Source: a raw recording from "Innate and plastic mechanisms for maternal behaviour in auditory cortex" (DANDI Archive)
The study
Pup mice away from the nest emit ultrasonic distress calls, and virgin females can learn to retrieve them while co-housed with a mother and litter. The authors imaged calcium in excitatory or inhibitory neurons of female auditory cortex during pure tones, recorded pup calls and altered calls, to ask how much call sensitivity is innate and how experience and oxytocin shape it.

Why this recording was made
It is one of many, collected to compare sound responses across cell types, sounds and levels of pup experience; it was not chosen for what it shows and may be uneventful. It shows the left auditory cortex in vivo of a pup-experienced (co-housed) C57BL/6 virgin. Prototypical calls, those with the most common interval between syllables, were played; the session name appears to list calls 71b, j6a and 61f. Sound times are not stored. Single grey panel, two-photon: a calcium indicator (type not given) in inhibitory neurons, brighter as calcium rises with firing. The clip runs 0 to 58.62 s, 230 frames about 0.26 s apart, from raw frames 837-1070 of 1220. A 5-frame running mean (1.3 s) and slight smoothing blur fast events; fine flicker is photon noise. Contrast is fixed; motion and bleaching are uncorrected. Scale not recorded; the view may be rotated or mirrored.

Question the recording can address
Does the brightness of individual inhibitory neurons change during a session of prototypical calls, and if so in which cells, when, and how alike are they?

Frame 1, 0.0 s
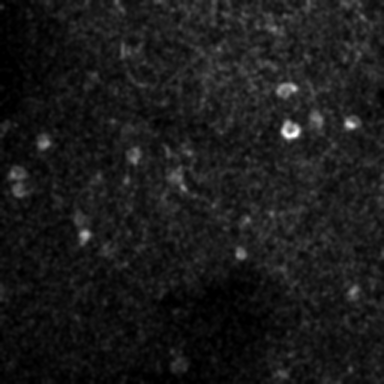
Inhibitory neurons of the auditory cortex are sampled here in a living, pup-experienced virgin female. Interneurons are a minority of cortical neurons, which fits the dozen or so scattered cell bodies separated by wide stretches of tissue where unlabelled excitatory cells presumably lie. In auditory cortex generally, sound-driven input from thalamus and neighbouring excitatory cells fires interneurons, whose GABA release limits the size, timing and tuning of excitatory responses. Spikes open voltage-gated calcium channels, so the indicator should brighten within a fraction of a second and fade more slowly. Prototypical pup calls test whether these cells are recruited, and whether together or individually; co-housing is thought to reshape this inhibition.

At this moment one soma far outshines the rest, its indicator filling a ring of cytoplasm around a darker nucleus, as expected of a healthy cell that keeps the sensor out of the nucleus. Two neighbours are moderately bright, while most others, including a close pair at the opposite side, are dim. A fine process leaves one faint central cell, probably a dendrite. The dark region below is probably a vessel's shadow. One frame cannot separate high calcium from strong indicator expression or better focus, so these differences serve as the baseline.

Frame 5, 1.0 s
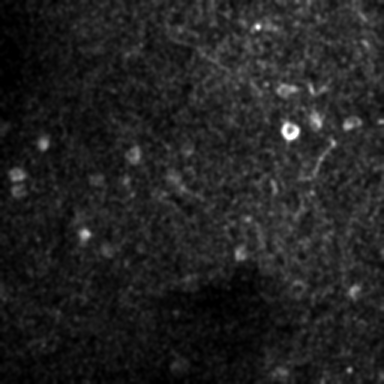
Calcium most likely rises in inhibitory dendrites and axons across the whole imaged tissue here, while the cortex also shifts slightly in depth. From about 0.6 s the neuropil brightens on both sides, reaching by 1.0 s roughly 45% above its start around the brightest cell and about 20% in the more distant half, and it leaves dark, round gaps that are probably unlabelled cell bodies. Sound-driven input would recruit many fine processes together like this, but arousal could too, and without sound times no call can be assigned.

The somata join unevenly. The brightest cell gains about 15% as its broken ring closes, one member of the close pair gains about a third and the other dims. A thin, kinked neurite, a V-shaped process and a bright punctum appear from about 0.8 s; calcium could light them, or focus could reveal them. The two moderately bright neighbours dim and change outline while the faint soma between them sharpens, which calcium alone would not do, so displacement contributes.

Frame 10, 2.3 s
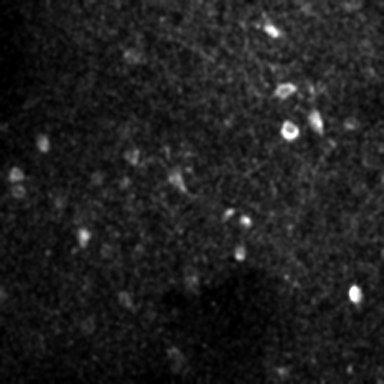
The shared neuropil signal peaks near 1.5 s, about half above its usual level, and has lost most of that gain by 2.3 s. This rise and fall suits a brief volley of calcium in inhibitory dendrites and axons. As it ends, the network also moves in depth: a bright soma emerges beside the distant punctum, two small profiles brighten near the central cells and the soma flanking the brightest cell becomes a sharp, elongated body, while the kinked neurite, the V-shaped process and a faint ring-shaped cell fade. Firing could brighten somata, but would not readily redraw them or erase another cell. The gradual exchange may be a quicker shift spread out by the running mean.

Two somata could be firing with or just after the neuropil. One member of the close pair peaks near 1.8 s and then fades in place, and the isolated soma beyond the shadowed region climbs about threefold to join the brightest cells. The isolated soma's outline also changes from irregular to compact oval, so refocusing could explain its rise. The other pair member stays dim, so recruitment is broad but not uniform.

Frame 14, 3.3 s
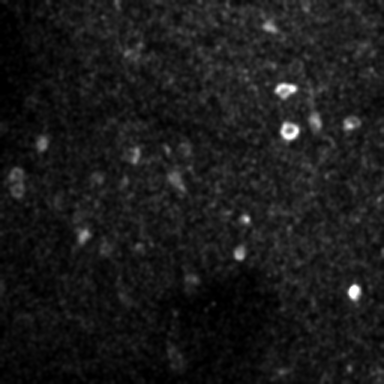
The calcium volley in the neuropil is over, its signal back at the starting level, while the focal plane keeps drifting through the inhibitory network. Beyond the elongated cell, a dim soma brightens steadily and resolves into cytoplasm around a darker nucleus. The brighter member of the close pair loses about another third of its signal while still ring-shaped, as calcium clearance would produce, leaving two similar faint rings. The soma beside the distant punctum and the small central profiles fade, one almost completely. Faint ring-shaped cells also emerge, perhaps including the one lost earlier, so the tissue may be partly returning; calcium would not readily expose some cells while removing others.

The elongated soma dims as thin processes show near its opposite poles, suggesting a bipolar interneuron, though continuity is uncertain. The irregular soma near the brightest ring gains signal, especially along one edge. It could contain some real calcium, but its outline changes too. The isolated soma stays bright without a clear decay, so its earlier rise still cannot be called a transient.

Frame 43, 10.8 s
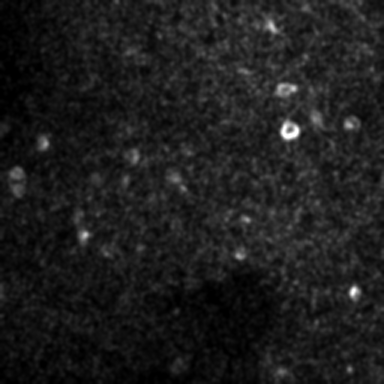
The inhibitory neurons now change individually rather than as a group, and the neuropil stays flat until a slight rise in the last half second. The best candidate for real activity is the ring-shaped soma beyond the elongated cell: it brightens from about 4.6 to 7.2 s, stays bright at 8.2 s and drops back by 9.5 s, while the brightest ring nearby holds nearly steady. That rise and fall would suit a bout of firing followed by calcium clearance. However, its nucleus looks more filled at 8.2 s and its outline is uneven at 9.5 s, so depth movement could contribute. A faint soma on the other side of the brightest cell appears and vanishes over much the same period, which could reflect either shared activity or shared displacement.

The irregular soma loses its earlier gain by about 4.6 s. The isolated soma stays bright until about 6 s, then loses nearly half its signal by 10.8 s, a slow decline that could be firing tapering off or drift in depth. Two small cells near the vessel shadow also end dimmer, whereas one member of the close pair ends slightly brighter and the other does not. These opposite trends give no sign of network-wide recruitment.

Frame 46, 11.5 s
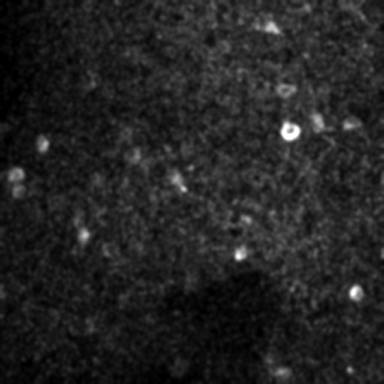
Calcium rises again across the inhibitory neuropil, starting near 10.7 s, about 10 s after the first such rise. The fine processes brighten on both sides of the tissue around dark, probably unlabelled cell bodies and reach about a third above their usual level by 11.5 s. Several somata rise with them: the small cell at the edge of the vessel shadow roughly doubles in place, one member of the close pair and the soma near it gain about half and a third, and the central cell and its process brighten. Such broad, brief recruitment fits synaptic input reaching many interneurons together, whether from sound or arousal; in other work movement activates VIP interneurons in auditory cortex (PMC6751373).

Displacement still contributes but does not look like a return to the depth near 1 s. Only a short hook near the elongated soma shows where the kinked neurite had been, and the V-shaped process does not return. The elongated soma sharpens with a process at its base, while the irregular soma dims and the soma beyond the elongated cell becomes a wedge, which calcium alone would not do. The second pair member gains little, so the somata are not recruited uniformly.

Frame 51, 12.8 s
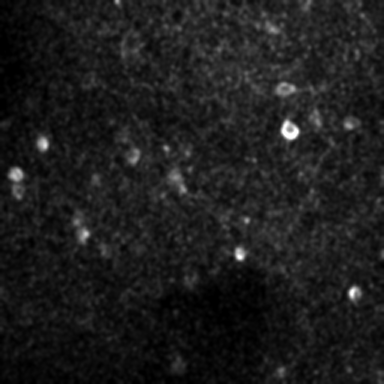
The shared calcium signal in the inhibitory neuropil clears within about a second, back close to its usual level by 12.8 s, while a few somata respond later. One member of the close pair and the nearby soma keep brightening after the neuropil has peaked and are brightest near 12.8 s. At about 12 s the pair member is a thickened ring around a nucleus still dark, so its rise looks like cytoplasmic calcium; by 12.8 s its centre has filled too. The other pair member hardly changes, which argues against illumination or a general shift. Firing that outlasts the synaptic volley, or slower calcium build-up in the soma, could produce this delay.

Focus also moves. The kinked neurite becomes clearer as the neuropil fades, so the two are not one signal. The elongated soma narrows and dims, the irregular soma resolves into an oval ring with a thin process, probably a dendrite, and the brightest cell becomes teardrop-shaped, perhaps where a dendrite begins. The cell at the vessel shadow stays bright, showing no clear decay.

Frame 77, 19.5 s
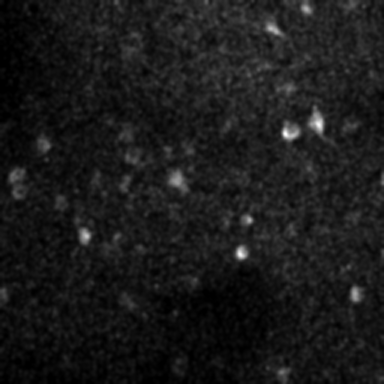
The close-pair member and the nearby soma that brightened after the last neuropil rise now fade over one to two seconds, as calcium clearance after brief firing would produce. The pair member becomes a ring around a dark nucleus again as it dims, with its outline otherwise unchanged, and the depth of the network is fairly steady, so this is among the better calcium signals so far. The vessel-shadow cell then brightens by about half from 17.9 to 18.7 s, before the main shift begins, and could also be firing.

The tissue moves quickly after 18.7 s, sliding slightly sideways as it changes depth. By 19.5 s the brightest ring loses about 40% of its signal and its upper rim, and the ring-shaped soma and the oval soma nearby almost vanish, while the elongated soma and two far-edge cells become sharp and bright. The neuropil barely changes during this exchange, so depth alone does not produce its larger rises. The elongated soma's tapered poles and its now apparently continuous process strengthen the bipolar interpretation; many VIP cells have this form in other neocortex (PMC4067953), though its subtype is unknown here.

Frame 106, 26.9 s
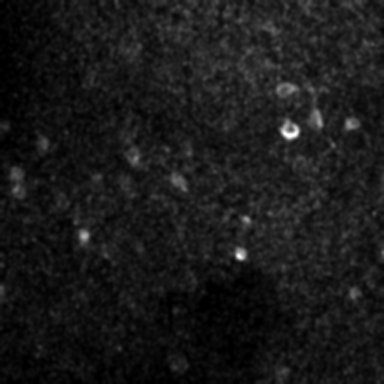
The network swings back through focus rather than responding as a group, and the neuropil stays flat throughout. By 20.7 s the two far-edge cells fade and the brightest ring regains its upper rim. A second, smaller exchange near 22 s sharpens the elongated soma and weakens the rings, before the oval soma re-forms by about 23 s. The elongated soma then dims as fine processes beyond its poles come into view. Reduced firing could dim it but would not reveal processes, although their alignment again fits a bipolar interneuron.

The small cell at the vessel shadow is the best candidate for a calcium change. It fades almost to background by 24.3 s, then climbs more than threefold between 25.1 and 26.4 s and is already declining at 26.9 s. The brightest ring and the elongated and oval somata hold nearly steady during the rise, so a burst of firing in this one cell is plausible. Its small neighbour brightened only early in the climb, and the soma beyond the elongated cell had begun brightening before it. The isolated soma dims and the close pair changes little, so shared recruitment is not seen here.

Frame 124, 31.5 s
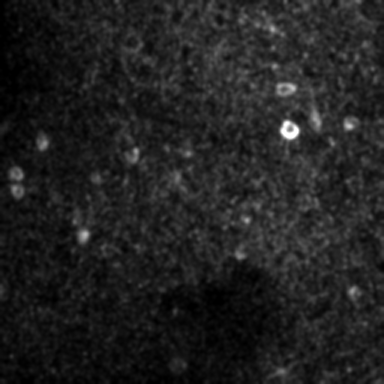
The vessel-shadow cell ends its burst-like signal, and the interval closes with the start of another calcium rise across the inhibitory neuropil. Between 26.9 and 27.9 s this cell loses most of its signal. About a third is gone by 27.4 s, while the rings hold steady, which suits calcium clearance after firing; the elongated soma then sharpens, the small neighbour broadens and the tissue slides slightly, so displacement probably contributes to the rest.

By 29.2 s the elongated soma has dimmed and the kinked neurite has appeared, while the neuropil is still at its usual level. The oval soma and close pair then resolve into clearer rings.

From about 31 s the neuropil brightens broadly around dark gaps, probably unlabelled cells, and is roughly a third above its usual level by 31.5 s. The brightest ring and one close-pair member brighten with it, whereas the kinked neurite does not strengthen. This is the third such rise. The first two began about 10 s apart and this one follows about 20 s later, spacing that a regular sound schedule would give, though arousal could also drive it and no call is recorded.

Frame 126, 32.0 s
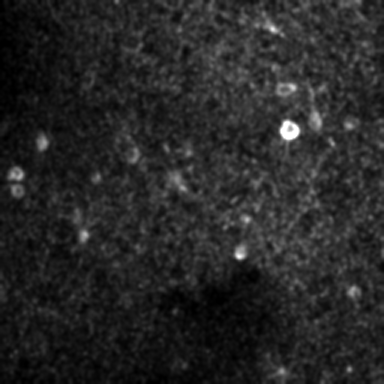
The inhibitory neuropil nears the top of its third and strongest shared calcium rise, more than half above its usual level at 32.0 s on both sides of the tissue. Several somata climb with it. The brightest ring reaches its highest signal yet with its outline intact, one close-pair member brightens clearly while keeping its dark nucleus, and the soma near it also gains. The vessel-shadow cell more than doubles from a dim wedge to one of the brighter somata, fast enough for spike-driven calcium entry, especially as the running mean slows apparent rises. The second close-pair member stays level and the soma beyond the elongated cell dims, so this is neither brighter illumination nor uniform recruitment. Broad synaptic drive that fires only some interneurons is the simplest reading; a call or arousal could provide it.

Displacement adds to the picture: the elongated soma broadens as its process becomes clearer, two faint rings at opposite edges of the tissue fade, and the vessel-shadow cell also fills out into a compact oval, so part of its rise may be refocusing. The central cell and its process brighten together, which either could explain.

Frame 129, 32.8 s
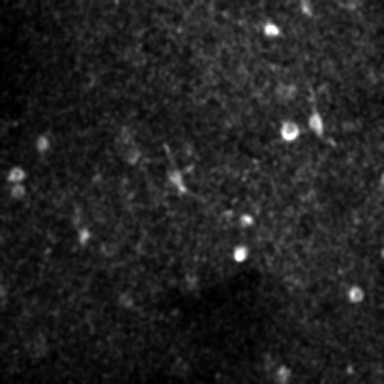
The shared neuropil calcium peaks near 32.3 s and falls steadily after it, while the tissue begins to move, repeating the exchange seen near 2.3 and 19.5 s. By 32.8 s the brightest ring loses its upper rim and the thin process beneath it, the oval soma dissolves into haze and the soma beyond the elongated cell nearly vanishes. Meanwhile the elongated soma sharpens, a far-edge cell turns from a streak into a compact bright body with a second emerging beside it, and the isolated soma resolves into a ring. The central cell now shows processes from opposite poles and probably a side branch, so its faint haze was a neuron mostly out of focus.

The vessel-shadow cell keeps brightening, but its small neighbour now joins it during this shift, so depth could contribute to both. The neuropil's fall is more likely calcium clearance, because the similar exchange near 19.5 s left the neuropil almost unchanged. One close-pair member holds its raised signal with its ring intact and the other is level, so the response remains selective. The order, neuropil first and movement within the next half second, resembles the first event and could mean that whatever drove the fibres also moved the animal.

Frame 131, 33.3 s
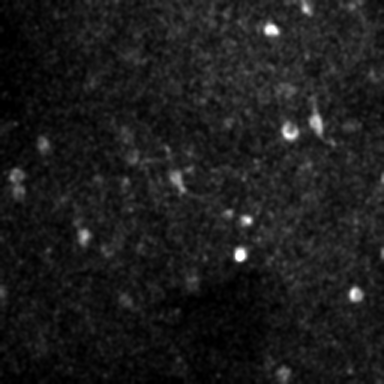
The shared calcium signal is now almost gone from the inhibitory neuropil, which returns close to its usual level by 33.3 s, about a second after its peak. The larger close-pair member loses about a third of its signal over the same half second, as calcium clearance would produce, although the pair also blurs.

The depth shift continues more slowly. The isolated soma, a ring at 32.8 s, fills its darker centre by 33.3 s, as if the focal plane were leaving its nucleus for cytoplasm above or below it. The brightest ring opens further at its upper rim, and the central cell's long process breaks up as a faint neurite appears nearby. Clearance would not readily fill a nucleus elsewhere or swap neurites.

The vessel-shadow cell and its small neighbour stay bright, as do the elongated soma and the far-edge cells. Indicator decay can outlast half a second, and the running mean spans longer than this interval, so the plateau cannot distinguish sustained firing from stable focus.

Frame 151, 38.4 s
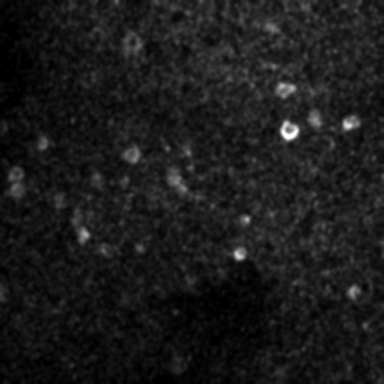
The central neuron brightens most here, but probably by a mixture of firing and refocusing. Its soma and the thick base of its process brighten together from 34.0 to 35.3 s while the brightest ring holds steady, which could be repeated spikes. The steepest part, to a peak near 35.8 s, comes as the elongated soma sharpens and the brightest ring starts losing about a quarter of its signal, so a passage through focus contributes. By 37.4 s the central cell is a faint haze without a clear outline.

Displacement frames the event. By 34.0 s the network reverses its last exchange: the brightest ring closes, the oval soma re-forms and the far-edge cell dims. Later the soma beyond the elongated cell brightens, and a distant ring-shaped cell emerges by 38.4 s. The vessel-shadow cell declines smoothly from about 34 s, at first while the ring is steady, as slow calcium clearance would; by 36.3 s a darker centre shows, so refocusing joins in. The close pair is back at its resting level by 34.0 s, and the neuropil stays flat, so shared recruitment does not recur.

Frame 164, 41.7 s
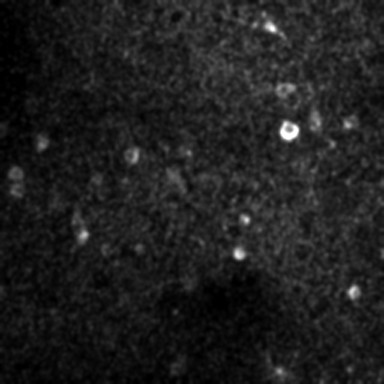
A fourth shared calcium rise begins in the inhibitory neuropil, about 10 s after the third. The fine processes gain slowly from about 39.5 s, then faster from 41.2 s, and are roughly 20% above their usual level around dark gaps by 41.7 s. The brightest ring thickens and the vessel-shadow cell, which had dipped until about 39.9 s, more than doubles over the same period. The vessel-shadow cell's small neighbour behaves separately: it stays compact, brightens to a peak near 40.7 to 41.2 s and is already fading as the neuropil surges, as brief firing and clearance would produce.

The network also drifts in depth. The distant ring-shaped cell that had just emerged is gone by 39.4 s. From 39.9 s the soma beyond the elongated cell shrinks to a faint wedge, the elongated soma lengthens, and from about 41 s the oval soma dims. A far-edge cell sharpens into a bright body with a tapering process, and another appears opposite with fine radiating processes, possibly a multipolar interneuron. Firing could brighten these cells but would not alone reveal their arbors. The close pair hardly changes yet, so recruitment is not uniform.

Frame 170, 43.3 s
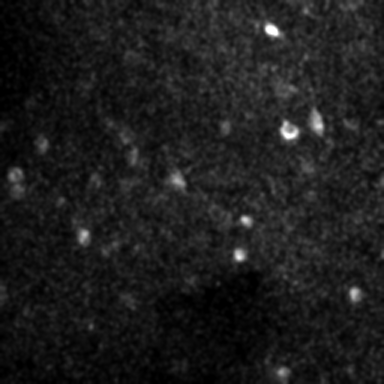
The inhibitory neuropil reaches its fourth calcium peak near 42.2 s, nearly 40% above its usual level and about 10 s after the third, and is largely back down by 43.3 s. The vessel-shadow cell rises by about half to a peak near 42.5 s in place, before the tissue moves, and one close-pair member gains about a third and then begins to fade. Both look more like calcium than refocusing, though the vessel-shadow cell's later fall coincides with displacement. The kinked neurite is also clearest around 42.2 to 42.7 s, and calcium or focus could light it.

The movement follows the calcium. From about 42.9 s the network makes the same exchange as near 2.3, 19.5 and 32.8 s: the brightest ring opens at its upper rim, the oval soma dissolves and the soma beyond the elongated cell nearly disappears, while the elongated soma and central cell sharpen and brighten. The far-edge cells lose their processes and become compact bodies, as expected when focus moves from dendrites into somata. This order, neuropil first and displacement about a second later, also occurred at 1.5 and 32.3 s. It suits a sound that both drives the cortex and makes the animal move, as sounds do in other mouse work (PMC9905016), though no sound time is stored.

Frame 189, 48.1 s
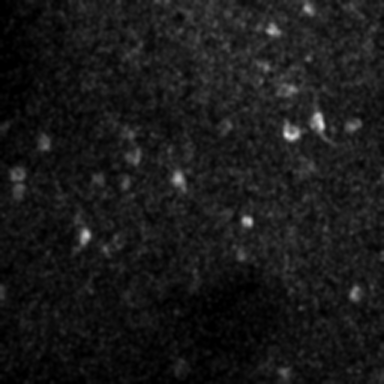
The inhibitory network moves out of the depth reached at 43.3 s and then partly back, with no sign of network-wide firing. By 45.6 to 46.6 s the brightest ring closes, the oval soma re-forms as a ring, and the elongated soma and central cell shrink, the latter nearly to its process. By 48.1 s the first two lose signal again, while the elongated soma sharpens with a curved process at its base and the far-edge cells return. The somata have also slid sideways together slightly, direct support for tissue movement. The return is incomplete, since the soma beyond the elongated cell stays visible.

The vessel-shadow cell and its small neighbour now part ways: the neighbour dips by 44.8 s and recovers from 46.6 s in place, whereas the vessel-shadow cell almost disappears between 46.6 and 48.1 s. The neighbour's rise could be firing, but the central cell recovers alongside it, and the vessel-shadow cell was similarly lost near 27.6 s as the elongated process sharpened, so depth remains the simpler explanation. The close pair changes little.

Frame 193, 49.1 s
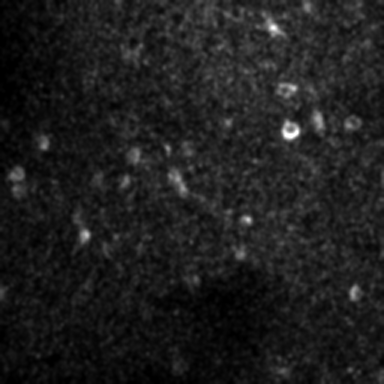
The inhibitory network quickly reverses the exchange seen at 48.1 s, and a weaker shared calcium rise starts with it. From about 48.5 s the neuropil brightens on both sides of the tissue, to about 15% above its usual level by 49.1 s. This is less than half of the earlier rises and comes about 7 s after the last, so it may be spontaneous or movement-linked rather than part of the same 10 s pattern.

Depth still explains most somatic change. Between 48.4 and 48.9 s the brightest ring closes its upper rim, the oval soma and the soma beyond the elongated cell resolve into clear rings around dark nuclei, and the elongated soma dims and loses its curved basal process. A far-edge cell changes from a compact body into a bright centre with radiating processes. Firing would not redraw cells in these opposite ways. The central soma becomes an elongated trunk, from which a faint process reaches toward the vessel-shadow cell's small neighbour by 49.1 s; this is probably a dendrite, and no contact can be inferred. That neighbour dims as the vessel-shadow cell partly returns, and the isolated soma changes little.

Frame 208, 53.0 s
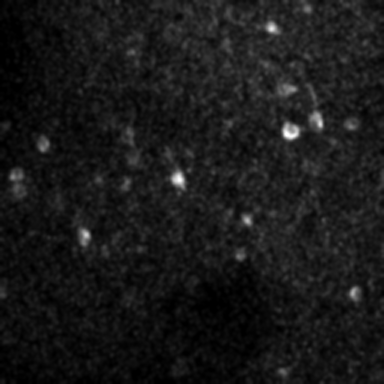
The small neuropil rise peaks near 49.5 s and is gone by about 50.9 s, after which the inhibitory network changes mainly through focus. The central neuron shows this best. From 49.7 to 50.4 s a process toward the vessel-shadow cell's small neighbour stands out, with a second at the opposite pole. By 51.7 s the first has shortened to a stub at the soma, and by 53.0 s the soma is compact and among the brightest cells. Calcium entering during spikes would not readily remove the dendrite, whereas a focal plane following an oblique process inward would. This weakens my earlier reading of firing near 35 s.

The other interneurons support a shift, slow at first and faster after 52.2 s: the oval ring collapses to a wedge, and the elongated soma brightens as a long, curved process appears at one pole. The vessel-shadow cell brightens modestly until about 52.2 s, then fades, a weak candidate for brief firing. The close pair changes little. The neuropil stays flat near 52.5 s, about 10 s after the strong rise at 42.2 s, as it did near 22 s, 10 s after the rise at 11.5 s. If sounds come every 10 s, not every one recruits the fibres.

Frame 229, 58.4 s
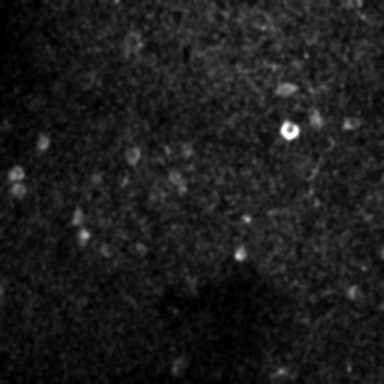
The inhibitory network swings through focus again and ends near the kinked-neurite depth, without a clear shared calcium response. By 54.8 s the brightest ring closes and the elongated soma loses its process. By 55.8 to 56.6 s this partly reverses, then resumes more strongly as the oval soma re-forms. The central neuron follows the same path: its soma dims as the dendrite toward the small neighbour reappears by 54.8 s, becomes compact again at 55.8 s and is only haze by 57.3 s. This supports refocusing along an oblique dendrite.

The vessel-shadow cell more than doubles from 56.6 to 58.4 s and is the best late candidate for firing. The larger close-pair member also gains about half over this time while keeping its ring, and the brightest ring thickens. All gain signal as faint rings and the neurite emerge, and the neuropil rises by only about a tenth, no more than this change of depth predicts, so refocusing could explain them. The small neighbour fades to under half by 57.3 s and partly returns, and the isolated soma dims. These cells vary individually here, and none of the changes can be assigned securely to calcium or calls.

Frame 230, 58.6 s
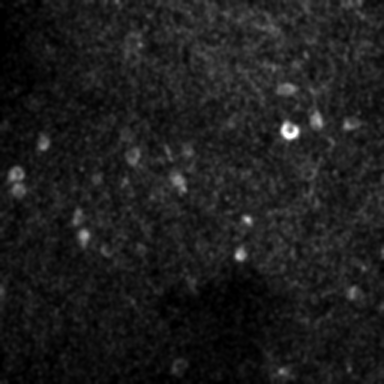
The inhibitory network starts another depth exchange in the final quarter second, and the direction matches the start of the earlier ones. The elongated soma sharpens and brightens as a process extends from its upper pole. The central neuron returns from haze to a compact soma with its stubby process, while the kinked neurite weakens and the brightest ring's upper rim thins slightly. Spikes could brighten the central soma this fast, but it has done this alongside the elongated soma before, so refocusing is likelier.

The vessel-shadow cell stays bright, neither supporting nor excluding firing, and its small neighbour brightens with the central cell. The close pair, isolated soma and neuropil barely change, so the clip ends without shared recruitment. Looking back, tissue movement explains most of the somatic changes, but not the four strong neuropil rises. Their spacing of about 10, 20 and 10 s suggests a regular stimulus, which stored sound times would have to confirm.

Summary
Auditory cortical interneurons release GABA that shapes how strongly, when and how selectively excitatory neurons respond to sound. Their indicator brightens when spikes or synaptic input let calcium in, but here focal depth also controls which parts of each cell contribute light.

Two processes overlap. The first is shared calcium in inhibitory dendrites and axons: the neuropil brightens across the tissue and fades within about two seconds, peaking near 1.5, 11.5, 32.3 and 42.2 s at roughly 50, 30, 55 and 40% above its usual level. A weaker rise follows near 49.5 s. Some somata join, most clearly one close-pair member, the soma near it, the brightest ring and the vessel-shadow cell, while others stay level or dim. The second is tissue displacement. Near 2.3, 19.5, 32.8, 43.3, 48.1 and 53.0 s somata lose or regain rims and neurites, often with a slight sideways slide, and the network then returns. Exchanges such as those at 19.5 and 48.1 s leave the neuropil nearly unchanged, so depth does not explain its strong rises.

Other single-cell candidates are the soma beyond the elongated cell (4.6 to 9.5 s) and the vessel-shadow cell (25.1 to 27.4 s).

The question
Yes, brightness changes, in two ways. The inhibitory neuropil rises together four times, with peaks about 10, 20 and 10 s apart, which fits slots about 10.2 s (40 frames) apart with nothing at the two slots near 22 and 52.5 s. In another call recording from this mouse and one from a different mouse, neuropil rises fall at the same point of a 40-frame cycle counted from the start of recording; two recordings from other mice show no such locking. A fixed sound schedule is therefore the likeliest cause, and these are probably call responses, but the schedule is inferred.

Individual somata are not alike. One close-pair member follows three of the four rises strongly while its partner barely changes; the vessel-shadow cell joins strongly from the second on and also brightens alone. The elongated, central and far-edge cells vary mainly with outline and neurite changes, so most of their variation cannot be assigned to firing.

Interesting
1. The responding and silent slots run yes, yes, no, yes, yes, no, and the neuropil trace repeats best after 120 frames, or three slots. The session name lists three calls, so two may drive this inhibitory network and one may not. I am fairly sure of the repetition in this clip, which holds only two cycles, and unsure of the cause. Stored call identities over the full session would test it.

2. Displacement follows the neuropil peak by up to about a second at 1.5, 32.3 and 42.2 s, but also occurs without one, as at 19.5 and 48.1 s. Sounds evoke small body movements in mice (PMC9905016), so calls may move the animal; arousal from movement could also add calcium. I am sure of displacement and unsure of its cause. Face and body video with a calcium-independent second label would separate these.

3. The elongated soma has tapered poles and aligned processes, clear on one side at 32.0 s. It is probably a bipolar interneuron, possibly VIP-expressing (PMC4067953); VIP cells disinhibit excitatory cells in auditory cortex (PMC6751373). I am moderately sure of the shape and unsure of the subtype. A depth stack and VIP labelling would test both.

4. The neuropil repeats more reliably than the somata, as in visual cortex (PMC5519560). Here it must come mainly from interneuron processes, so broad synaptic drive may fire only some cells. Motion-corrected volumetric imaging with silent trials would test this.

